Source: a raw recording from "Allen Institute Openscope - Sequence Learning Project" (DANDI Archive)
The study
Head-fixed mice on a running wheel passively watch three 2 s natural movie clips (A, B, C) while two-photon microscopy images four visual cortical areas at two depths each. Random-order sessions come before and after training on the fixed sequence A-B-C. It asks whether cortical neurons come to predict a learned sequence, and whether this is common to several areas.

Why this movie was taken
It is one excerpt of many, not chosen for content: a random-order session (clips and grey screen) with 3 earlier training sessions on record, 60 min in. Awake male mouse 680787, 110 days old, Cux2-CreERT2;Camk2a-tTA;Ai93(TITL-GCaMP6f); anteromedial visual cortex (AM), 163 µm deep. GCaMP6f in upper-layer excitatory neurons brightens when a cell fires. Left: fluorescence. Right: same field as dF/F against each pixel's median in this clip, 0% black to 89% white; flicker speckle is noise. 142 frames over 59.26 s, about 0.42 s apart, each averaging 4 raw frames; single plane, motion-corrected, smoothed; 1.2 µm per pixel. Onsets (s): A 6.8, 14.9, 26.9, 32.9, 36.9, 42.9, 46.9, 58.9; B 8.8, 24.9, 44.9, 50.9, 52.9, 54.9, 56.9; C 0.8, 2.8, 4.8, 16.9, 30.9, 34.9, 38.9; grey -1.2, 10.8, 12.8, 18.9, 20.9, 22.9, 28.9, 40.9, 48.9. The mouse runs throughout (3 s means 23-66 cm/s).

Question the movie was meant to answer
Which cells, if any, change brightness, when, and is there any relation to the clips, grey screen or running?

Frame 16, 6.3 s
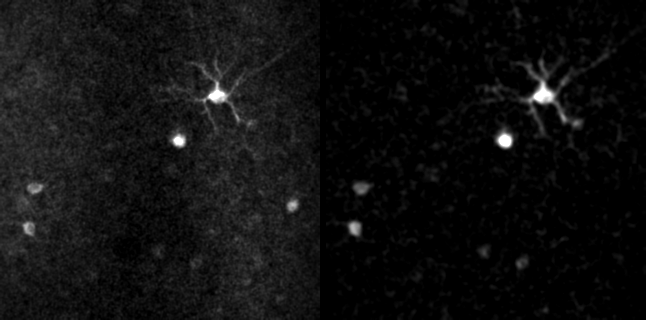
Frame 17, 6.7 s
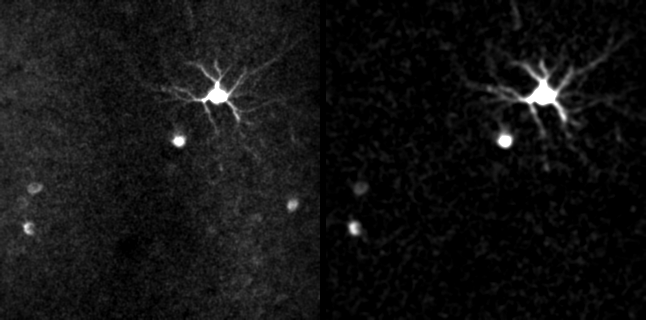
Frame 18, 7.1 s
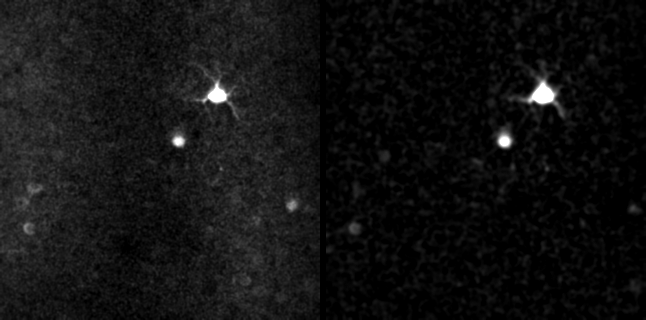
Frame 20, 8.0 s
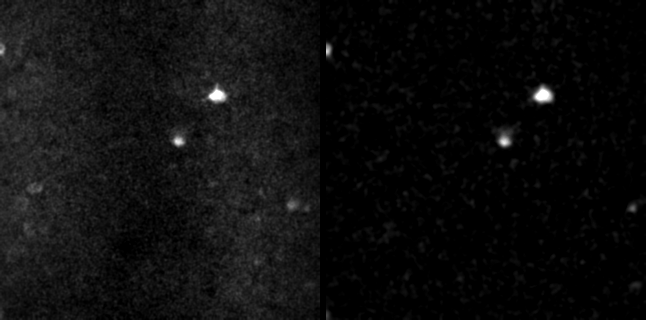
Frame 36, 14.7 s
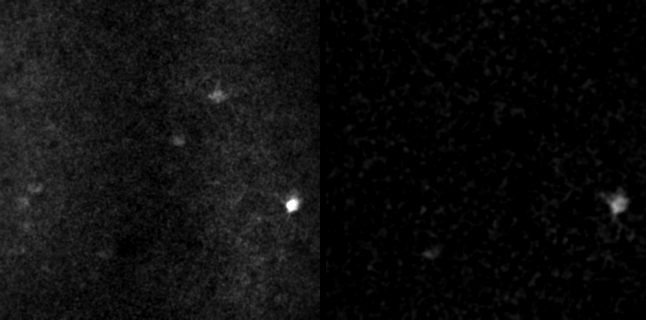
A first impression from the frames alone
The same loose group of weak cells seems to light together twice, each time about 1.6 s into a clip. Seen: at 8.4 s (frame 21) the triangular cell and a dim lower cell are both raised in dF/F, and the small cell beside the edge neuron, clear at 8.0 s, is fading. At 18.5 s (frame 45) signal appears at the same three places. The first time falls 1.6 s into A and the second 1.6 s into C, with different earlier clips. The notes treated these as unrelated single turns. Inference: a recurring co-active assembly tied to elapsed clip time or internal state rather than clip content. Two of the three members are faint, and I compared positions by eye on the contact sheets.

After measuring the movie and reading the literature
One of three cells prefers clip A's end
Three weakly active mouse visual-cortex cells did brighten within about a second of each other twice, but the full trio did not do so in two other one-minute recordings of the same cells, and the clearest of them turned out to respond mainly near the end of movie clip A.

The first reader saw three weak cells light together twice, about 1.6 s into a clip, and suggested an assembly following elapsed time or internal state rather than clip content. First, what could not be tested: the full session, a naive session and eye or pupil data were unavailable, so this rests on three separate minutes from one mouse.

The cells are real and exceed noise after neuropil subtraction; T and D sit at the same place in both windows. Raw data were projected from one plane and averaged four frames at a time. Averaging blurs order below about 0.4 s but cannot create separate soma-shaped transients in distant cells, and motion and focus measures do not explain both windows, although frame 21 is a low outlier. The timing is looser than stated: E, then T with D, in the first window; D, E, then T in the second.

The trio looks rare against circular shifts (p 0.0002-0.003), but it was picked by eye, and 47-99% of shuffled rasters contain some triple that meets twice. Two recordings nine and seven days earlier show the same field. The trio meets in 0 of 2 of them. This is not proof of independence. Pooled over three movies, T-E and D-E coincidences exceed chance (p 0.002-0.010), T and E traces correlate in one other movie and T and D in the other. In the other movies alone no pair's event coincidences are significant (p 0.20-1.0). A loose shared drive or state therefore stays open, at about 40%.

What is clear concerns T alone, one of three cells. Its transients peak 1.6-1.8 s after clip A begins on all three days. In the two other movies its 7 late rises all fall in A, none in 44 other presentations; in this movie 3 of 7 A (one weak) and 1 of 22 others. The pooled result survives a search over labels and windows, though this movie alone is marginal (p 0.03-0.055). T gave a clear response to only 9 of 21 A presentations, and its largest event here, the second joint one, is in C. D and E show no clip preference, with little power for D.

So T follows a moment in one clip, not time since any clip began; the proposed elapsed-time assembly is not supported. Why T fires there is untested. Responses to particular movie segments are already established in AM-PM, and V1 movie episodes are known to be stable in time but variable in gain; layer 2/3 ensembles are also established. No source paper was found. Anticipation of the trained successor B is not excluded, but nothing favours it.

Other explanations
1. Recurring assembly tied to elapsed clip time regardless of clip: about 3%. For: two windows, in A and C; the hand-picked trio is rare against circular shifts (p 0.0002-0.003). Against: 47-99% of shuffled rasters hold some triple with two or more joint events; full trio 0 of 2 other movies; T's late rises are 10 in A and 1 in other stimuli; no population clip-phase locking by the independent-shift test (p 0.10-0.96).

2. Loose shared state or partly shared drive, content-independent or not: about 40%. For: pooled over three movies T-E p 0.008-0.010 and D-E p 0.002-0.009; T-D p 0.06-0.11. T-E trace r 0.35 (p 0.03) in rec_16014760; T-D r 0.30 (none of 132 shifts as high) in rec_16014792, where D has no threshold event. More repeated triples than shifts in this clip (27 vs 1.2, dendrites not fully merged; 10 vs 2.3). Against: event coincidence in the two other movies alone is not significant for any pair (p 0.20-1.0), so the pooled values rest on the events that prompted the claim; the triple excess fails at a 3-frame window (p 0.13-0.18); with ROIs merged, synchrony here is at chance (variance ratio 1.01, p 0.44), though two-second-class synchrony does exceed chance in rec_16014760, rec_16014792 and rec_16014665.

3. Clip A driving E then T, a special case of 2 (not added to its probability): for, E precedes T in A at 7.6/8.4 s and, in rec_16014760, at 11.8/12.6 s (25.6/26.5 s lies on a long E plateau). Against: E shows no label preference.

4. Focus, motion, neuropil or averaging artefact: under 3%.

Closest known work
Nearest: PMC10619982 (passages opened): neurons in LGN, V1 and AM-PM have 'movie-fields', elevated firing in particular movie segments. Same: segment-specific response in AM. Differs: another Allen Brain Observatory dataset with one silent movie, not three 2 s clips in random order. Left as new: only this one cell's moment, tracked over three days in AM, which is not a new kind of result.

PMC8397750 (passages opened): V1 excitatory neurons, two-photon, natural movies; sparse episodes stable in time but variable in gain over weeks. Same: T keeps its moment at days 101, 103 and 110 and fails on many presentations. Differs: V1, not AM.

PMC8376248 (passages opened): layer 2/3 ensembles in awake mouse visual cortex, spontaneous and evoked, tested with circular shifts; some last weeks, some appear in one session. Same: the framework the first reader proposed. Differs: many more repeats; our full trio lacks recurrence.

PMC8397766 (listed only): drift of natural-movie responses in mouse V1. PMC10849505 (listed only): sequence timing and omission responses in V1.

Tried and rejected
Trio as significant: nominal p 0.0002-0.003, rejected because hand-picked; 47-99% of shuffles yield some such triple.

Pure coincidence as settled: withdrawn after the pair tests, which left some excess T-E, D-E and T-D correlation.

Focus/motion artefact for both windows: rejected.

Clip-phase locking of the whole field: Rayleigh p < 0.02 in all three same-mouse movies, not upheld after merging ROIs with independent shifts (0.10, 0.14, 0.11); one joint-shift value was 0.049.

Clip preference for D and E: none found by the test that detects T, but D has only 3 threshold events in three minutes, so the test has little power.

Not runnable: full-session traces, naive session, scrambled clips, eye or pupil data.

